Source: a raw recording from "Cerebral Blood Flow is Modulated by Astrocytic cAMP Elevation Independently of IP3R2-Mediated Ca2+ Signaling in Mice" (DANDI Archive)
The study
Astrocytes wrap the brain's blood vessels. The authors express bPAC, a bacterial enzyme that makes cAMP under blue light, in mouse cortical astrocytes and ask whether raised astrocyte cAMP changes vessel diameter, and whether calcium release through IP3R2 is needed. IP3R2 knockouts, startle and whisker stimulation are comparisons.

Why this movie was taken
It is one of many recordings, from the control group for the bPAC mice, and was not chosen for what it shows. Female C57BL/6j mouse, 11 weeks, ketamine-xylazine anaesthesia; somatosensory cortex from above, one-photon macroscope. Left: fluorescence of a red astrocyte calcium indicator (brighter when calcium rises); vessels are dark, single cells are not resolved. Right: smoothed brightness change from the first 14 s (mid-grey none, white brighter, black dimmer; -20% to +20%). A 25 ms blue pulse is expected at about 14 s, but its time is inferred from other recordings. The clip is an excerpt, 0 to 89.4 s, 150 frames, about 0.6 s apart, each averaging three raw frames. Scale not recorded. Motion and bleaching are uncorrected; blood volume, movement and bleaching also change brightness. The picture may be rotated or mirrored.

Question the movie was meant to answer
In a control mouse, does the blue pulse alone change the astrocyte calcium signal or the vessels, and if so when and where?

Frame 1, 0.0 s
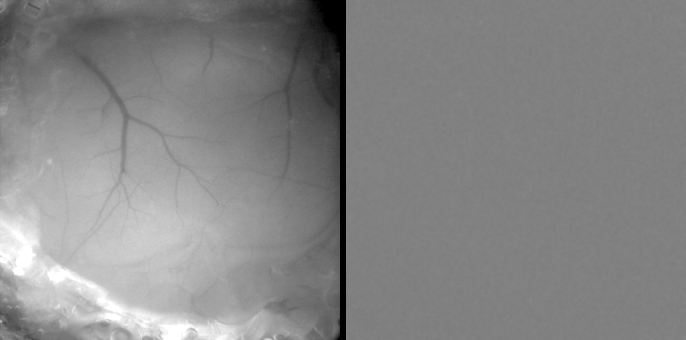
The system is the surface of a living mouse somatosensory cortex, where astrocytes fill the tissue between neurons and press their endfeet against blood vessels. Astrocyte calcium rises largely when Gq-coupled receptors, such as those for noradrenaline, generate IP3 and open IP3R2 channels on the endoplasmic reticulum. In other work, astrocyte signals have been linked to both dilation and constriction, through effects on the contractile mural cells of the vessel wall. This animal is a control, so it presumably lacks bPAC and blue light should not make cAMP in its astrocytes. The pulse therefore tests whether light alone, through heating, an effect on the indicator or a sensory response, can alter calcium or vessel calibre.

For now the cortex is at rest. The indicator gives a diffuse glow pooled from many astrocytes, while blood absorbs light and leaves two main surface vessels and their finer branches dark; arteries and veins cannot be told apart by shape alone here. The brightest rim probably belongs to the window edge rather than to active astrocytes. The change map is almost uniformly neutral, so no region departs clearly from baseline. Ketamine-xylazine probably helps keep it quiet, since xylazine suppresses noradrenaline release and anaesthesia dampens astrocyte calcium.

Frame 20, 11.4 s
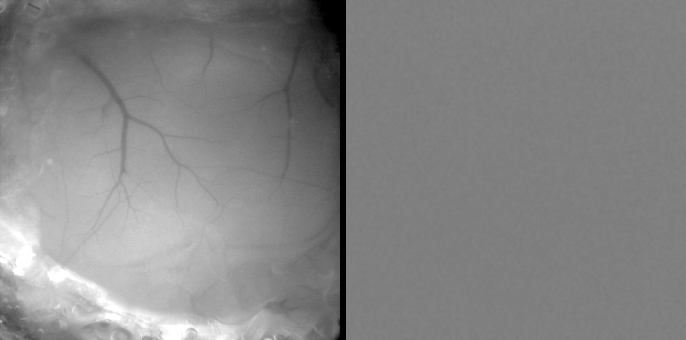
The cortex stays at rest through these pre-pulse seconds: no astrocyte calcium rise or wave appears in the pooled signal, and the surface vessels do not change visibly in width. The signal is not perfectly flat, because the map slips by about 0.04% per second, or roughly 0.4% over the interval. A decline this slow and broad suits bleaching and is already under way before any blue light is expected.

The surface vessels carry a weak rhythm. The largest vessel is slightly darker than the surrounding cortex at 1.8 s, brighter near 5 s, darker again at 7.8 s and brighter at 9.6 s, then falling by 11.4 s, a swing of about 0.3% either way over 5 to 6 s. The other main vessel follows in step but more weakly. A signal confined to vessels and shared between them probably reflects blood, through its volume, oxygenation or small calibre changes, rather than calcium in endfeet. The tissue does not shift measurably sideways. This sets the baseline variability that any response to the pulse must exceed.

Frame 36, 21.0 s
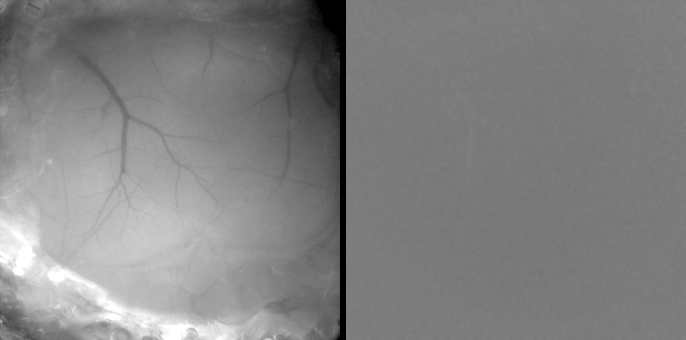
The astrocytes show no calcium rise in the roughly 7 s after the expected blue pulse, and the slow dimming continues at its pre-pulse rate with no clear step. By 21.0 s the central cortex is just under 1% below baseline, which bleaching, more absorbing blood or a small fall in calcium could explain. A receptor-driven release through IP3R2, as in a startle response, would usually appear within several seconds, so the light probably did not arouse this anaesthetised animal. This only holds if the pulse came when inferred, since no flash is evident.

The vessels keep the rhythm they had before the pulse. The largest vessel is darkest at 13.2 s, brighter at 16.2 s, darker at 18.6 s and brighter again at 21.0 s, each turn arriving on the earlier 5 to 6 s schedule and at the earlier size. Blue light can itself relax arterial smooth muscle and dilate arterioles in unmodified mice under ketamine-xylazine, above an energy threshold [PMC5290324]. No lasting darkening or widening of the vessels appears here, so this pulse produced no photodilation that these vessels reveal.

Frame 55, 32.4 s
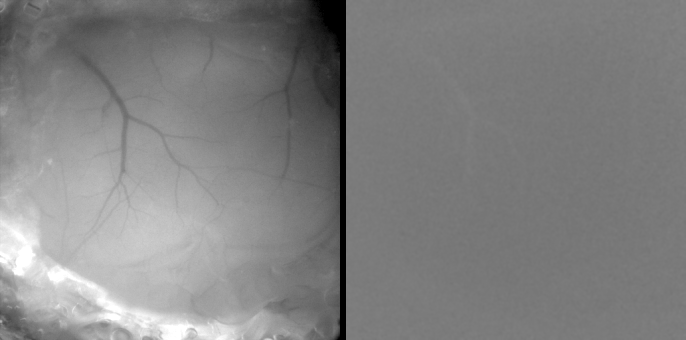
The astrocytes remain quiet to about 18 s after the expected pulse, with no calcium wave or local rise crossing the cortex. The broad dimming deepens slowly, from about 0.7% to 1%, at the same rate as before the pulse, so bleaching or a gradual change in blood volume remains at least as likely as a fall in calcium.

The vessels continue their regular cycle. The largest vessel turns slightly darker near 24 s, brighter at 26.4 s, darker at 29.4 s and brighter again at 32.4 s, when its side branch is also clear and the other main vessel brightens with it. The trace is a single symmetrical line, without a dark partner on one side, which fits less absorbing blood or slight narrowing rather than sideways tissue movement. Its alternation about every 5 to 6 s, begun before the pulse, argues against a response to light. Arteriolar vasomotion near 0.15 Hz in anaesthetised mice [PMC10942987] is one candidate, and heartbeat sampled too slowly another. The vessel's width shows no resolvable change.

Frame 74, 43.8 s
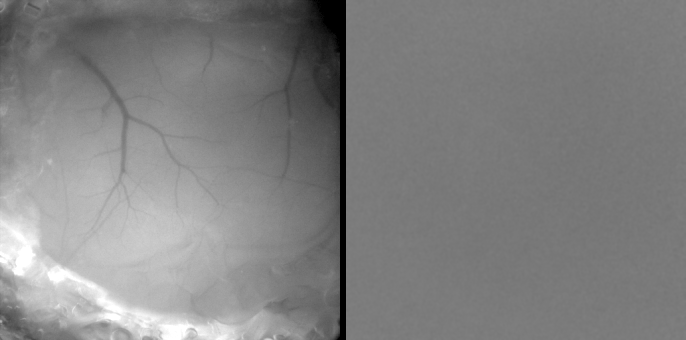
The astrocytes stay quiet to about 30 s after the expected pulse, with no calcium rise or wave crossing the cortex. The broad dimming continues with a slow ripple: it reaches about 1.7% near 39.6 s, then eases to about 1.2% at 43.8 s. The bright margin outside the cortex shares this rebound, so it probably comes from illumination or scattered light rather than a late astrocyte response. The delay is now long enough that a slow response to light should have begun to show, which weakens the case for one, if the pulse came when inferred.

The vessels keep their weak cycle. The largest vessel's brighter trace is gone by 34.2 s, returns from about 37 to 39.6 s, fades by 40.8 s, is slightly dark near 41.4 to 42.0 s and is only starting to return at 43.8 s. With earlier bright phases near 21, 26.4 and 32.4 s, the spacing is roughly 5 to 6.5 s. A slow mural-cell rhythm would suit this, though heartbeat sampled too slowly could look the same. The width does not visibly change, so there is no sign of lasting dilation or constriction.

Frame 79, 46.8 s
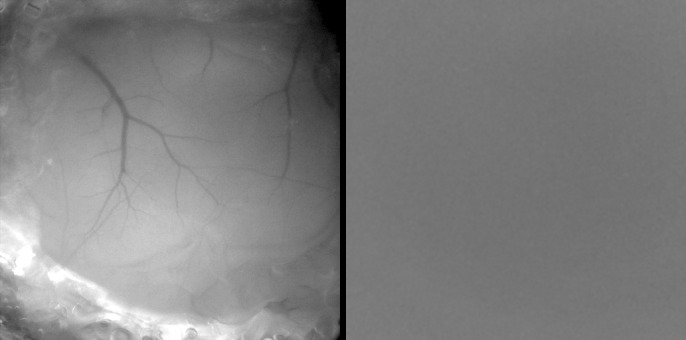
The astrocytes remain quiet to about 33 s after the expected pulse, with no calcium rise or wave in the pooled signal. The central cortex dims from about 1.3% to nearly 2% below baseline by 46.8 s, mostly undoing the brief easing seen near 43.8 s. The margin outside the cortex shared that easing, so this short step probably reflects illumination or scattered light, while the slower decline beneath it still suits bleaching or slightly more absorbing blood at least as well as falling astrocyte calcium.

The vessels pass through another cycle: the largest vessel is brightest at 45.0 to 45.6 s and level with the surrounding cortex by 46.8 s, while its width does not visibly change. This comes about 6 s after the last bright phase. The rise began before 45 s and the fall takes more than a second, so the change is a smooth swing rather than a sudden flicker. The pace is somewhat faster than the 0.1 Hz often quoted for vasomotion, although arterioles in anaesthetised mice have averaged about 0.15 Hz [PMC10942987]. Similar swings before the pulse argue against a light effect.

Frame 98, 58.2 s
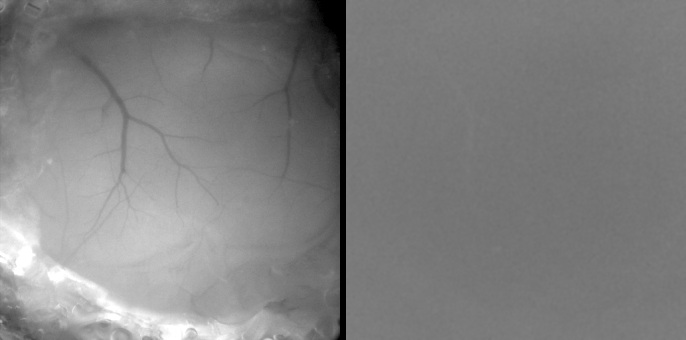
The astrocytes remain quiet to about 44 s after the expected pulse, with no calcium wave or local rise in the pooled signal. The slow dimming carries on, with a ripple from about 1.5% to 2.3% below baseline and back to about 1.7% by 58.2 s. The bright margin outside the cortex ripples with it, so these small rebounds are probably illumination or scattered light rather than calcium. A light-driven response that builds over tens of seconds is now also unlikely at this scale, where brief signals in single cells or endfeet would be averaged away.

The vessels hold their cycle. The largest vessel is brighter from about 50 to 51.6 s, slightly dark at 54.6 s and brighter again from 57.0 to 58.2 s, so the two bright phases lie about 6 s apart, in keeping with the earlier spacing. The other main vessel follows in step. A rhythm this regular and shared suggests one slow circulatory influence on both vessels, whether vasomotion, pressure or heartbeat sampled too slowly. The width shows no visible change, so there is no sign of lasting dilation or constriction.

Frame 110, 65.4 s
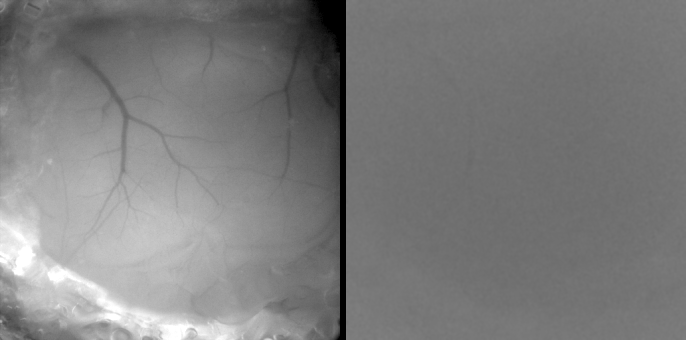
The astrocytes remain quiet to about 51 s after the expected pulse, with no calcium rise or wave in the pooled signal. The broad central dimming deepens from just under 2% to about 2.5%, a slow, edgeless change that bleaching or blood volume could explain without any fall in calcium.

The largest vessel swings to both sides of its baseline: its brighter trace is lost by 59.4 s, returns along the trunk and side branch from 61.2 to 63.0 s, fades by 64.2 s and becomes a faint darker trace at 65.4 s, like the one at 1.8 s. The dark phase is one symmetrical line along the vessel, with no paired bright edge, and the cortex stays in place, so more absorbing blood, a change in its oxygenation or very slight widening fits better than sideways tissue movement. The whole swing would need a calibre change of only about 1 to 2% either way, too small to see as a change in width. The vessel passes back and forth through baseline, so this is not evidence of lasting dilation.

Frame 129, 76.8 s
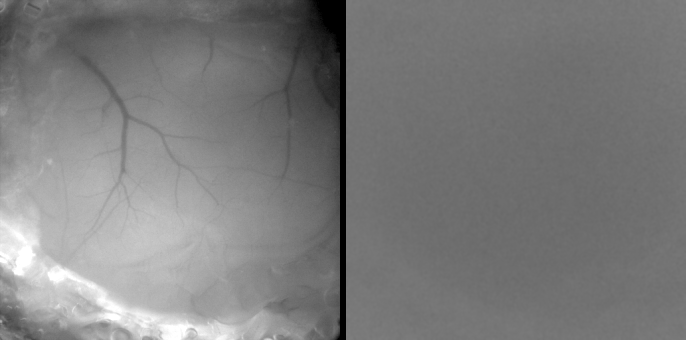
The astrocytes remain quiet to about 62 s after the expected pulse, with no calcium rise or wave in the pooled signal. The dimming reaches about 2.8% over the central cortex and is weaker toward the window margin. That pattern would suit indicator bleaching where excitation is strongest, but more absorbing blood or a small fall in calcium would also be strongest in cortex. The margin outside the cortex dims too, though less, so not all of the decline need come from astrocytes.

The vessels complete about two more cycles. The largest vessel leaves its faint darker state after 66 s, is brightest near 68.4 s, slightly dark at 70.8 to 71.4 s, brightest again along the trunk and side branch near 73.8 s and nearly level with the cortex by 76.8 s. Each rise or fall takes about 2.5 to 3 s, smooth enough for a slow vascular rhythm. Breathing at the 2 to 3 Hz reported under this anaesthetic [PMC5290324] would not appear at this pace with this frame rate, whereas a heartbeat near five per second could. The vessel keeps its apparent width, so no late dilation or constriction is resolved.

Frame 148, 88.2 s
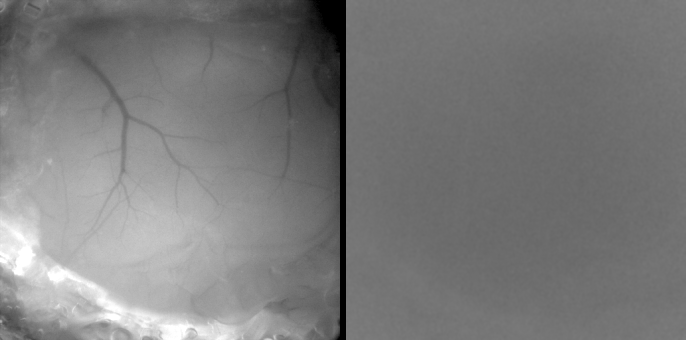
The astrocytes stay quiet to about 74 s after the expected pulse, with no calcium rise or wave in the pooled signal. The broad dimming has built up almost steadily to about 3% over the central cortex. It began before the expected pulse and did not step or change rate after it, which fits bleaching best, although slowly rising blood volume or falling calcium is not excluded.

The vessels repeat their cycle. The largest vessel is brighter from 78.6 to 79.8 s, level with the cortex near 81.6 s, clearest along the trunk and side branch at 84.0 to 84.6 s and nearly gone by 86.4 to 88.2 s. The other main vessel brightens with it, more weakly. Across the recording the cycle averages about 5.7 s, near 0.17 Hz, before and after the expected pulse alike. It now swings around a slightly brighter level than at the start, probably because the surrounding cortex has dimmed more than the light seen over the vessels.

Overall, this control shows no detectable light-evoked astrocyte calcium or vessel response, if the pulse came when inferred; small or single-cell responses could be missed.

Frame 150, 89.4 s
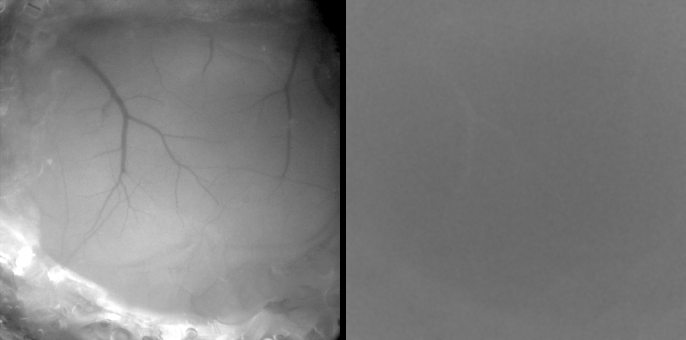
The astrocytes end the recording quiet, about 75 s after the expected pulse, with no calcium rise or wave in the pooled signal and no further visible change in the cortical dimming, which stands near 3%.

The vessels are caught on the rising side of one more cycle: the largest vessel is close to the surrounding cortex at 88.2 s, already partly brighter at 88.8 s and clearly brighter along its trunk and side branch at 89.4 s, about 5 s after the last bright phase. The rise is spread over nearly 2 s, so it is not too quick for mural cells, which in other work usually change vessel calibre over seconds. Slow vasomotion, a slow pressure or oxygenation rhythm, and heartbeat sampled too slowly all remain possible. The vessel's width shows no resolvable change, and similar phases preceded the pulse, so this late one is not evidence of a light effect.

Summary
Cortical astrocytes release stored calcium, largely through IP3R2, when receptors such as those for noradrenaline are activated, and their endfeet can influence the mural cells that set vessel calibre. This control presumably lacks bPAC, so blue light should not raise astrocyte cAMP.

The pooled astrocyte signal was free of any rise or wave from 0 to 89.4 s. The cortex instead dimmed almost steadily, by about 0.04% per second from before the expected pulse, to just under 1% at 21 s and about 3% at the end. No clear step or change of rate followed the expected pulse, which probably means bleaching, though increasing blood volume or falling calcium could contribute.

The surface vessels swung weakly but regularly around baseline, about every 5.7 s (0.17 Hz), before and after the expected pulse. The largest vessel was brighter, for example, at 9.6, 32.4, 51, 62.4, 84 and 89.4 s, and darker at 1.8, 13.2, 29.4 and 65.4 s. Both main vessels moved together, without measurable tissue movement or a resolvable change in width. The cause is unproven.

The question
The movie answers partly. I saw no astrocyte calcium rise and no lasting vessel response that could be attributed to the blue pulse. The vessel rhythm ran through 14 s without a jump or change in size: dark at 13.2 s, bright at 16.2 s, dark at 18.6 s, bright at 21.0 s. For comparison, in one bPAC mouse of this study given the same 25 ms pulse, the pooled signal rose by about 30% and peaked near 20 s. A response of that size is plainly absent here.

The negative is limited: no flash is evident, so delivery and timing are inferred; the slow dimming could hide a small calcium fall; and single-cell, endfoot or calibre changes of 1 to 2% would be missed. If the clear vessels are veins, an arterial response could also escape notice. Blue light alone can dilate arterioles under ketamine-xylazine above an energy threshold [PMC5290324], so the result applies only to this unknown dose. One animal under anaesthesia cannot establish that light has no effect.

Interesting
1. One rhythm near 0.17 Hz runs through both main vessels, their branches and the broad dark band at the window edge, which may be a large draining vein or sinus. I am confident that it recurs and is shared, and that sideways movement does not cause it. Arteriolar vasomotion has averaged about 0.15 Hz in anaesthetised mice, with venules nearly still [PMC10942987], so a venous rhythm would need another source, such as passed-on pressure, oxygenation or heartbeat near five per second sampled too slowly. It was not dominant in another anaesthetised recording with the same vessel pattern. Unaveraged fast frames with an electrocardiogram, and identification of arteries and veins, would decide.

2. The slow dimming is stronger over central cortex than toward the window margin, but the margin outside the cortex dims too. Small ripples in it, such as those near 44 and 58 s, are shared with the bright rim and are probably illumination or scattered light. I am confident of the drift, with low to moderate confidence in bleaching. Recordings without a pulse, varied excitation power, a calcium-insensitive red fluorophore and reflectance imaging would separate the causes.

3. No spontaneous astrocyte wave appears in 89 s. In an awake recording listed under the same subject and showing the same vessel pattern, the cortex brightened broadly by about 10% near 8, 39 and 69 s, the first before the light. This suggests that anaesthesia quietens the astrocytes, as reported elsewhere [PMC9352348], with moderate confidence, because the sessions also differ in day and pulse. Repeated awake and anaesthetised sessions with two-photon endfoot imaging would test it.

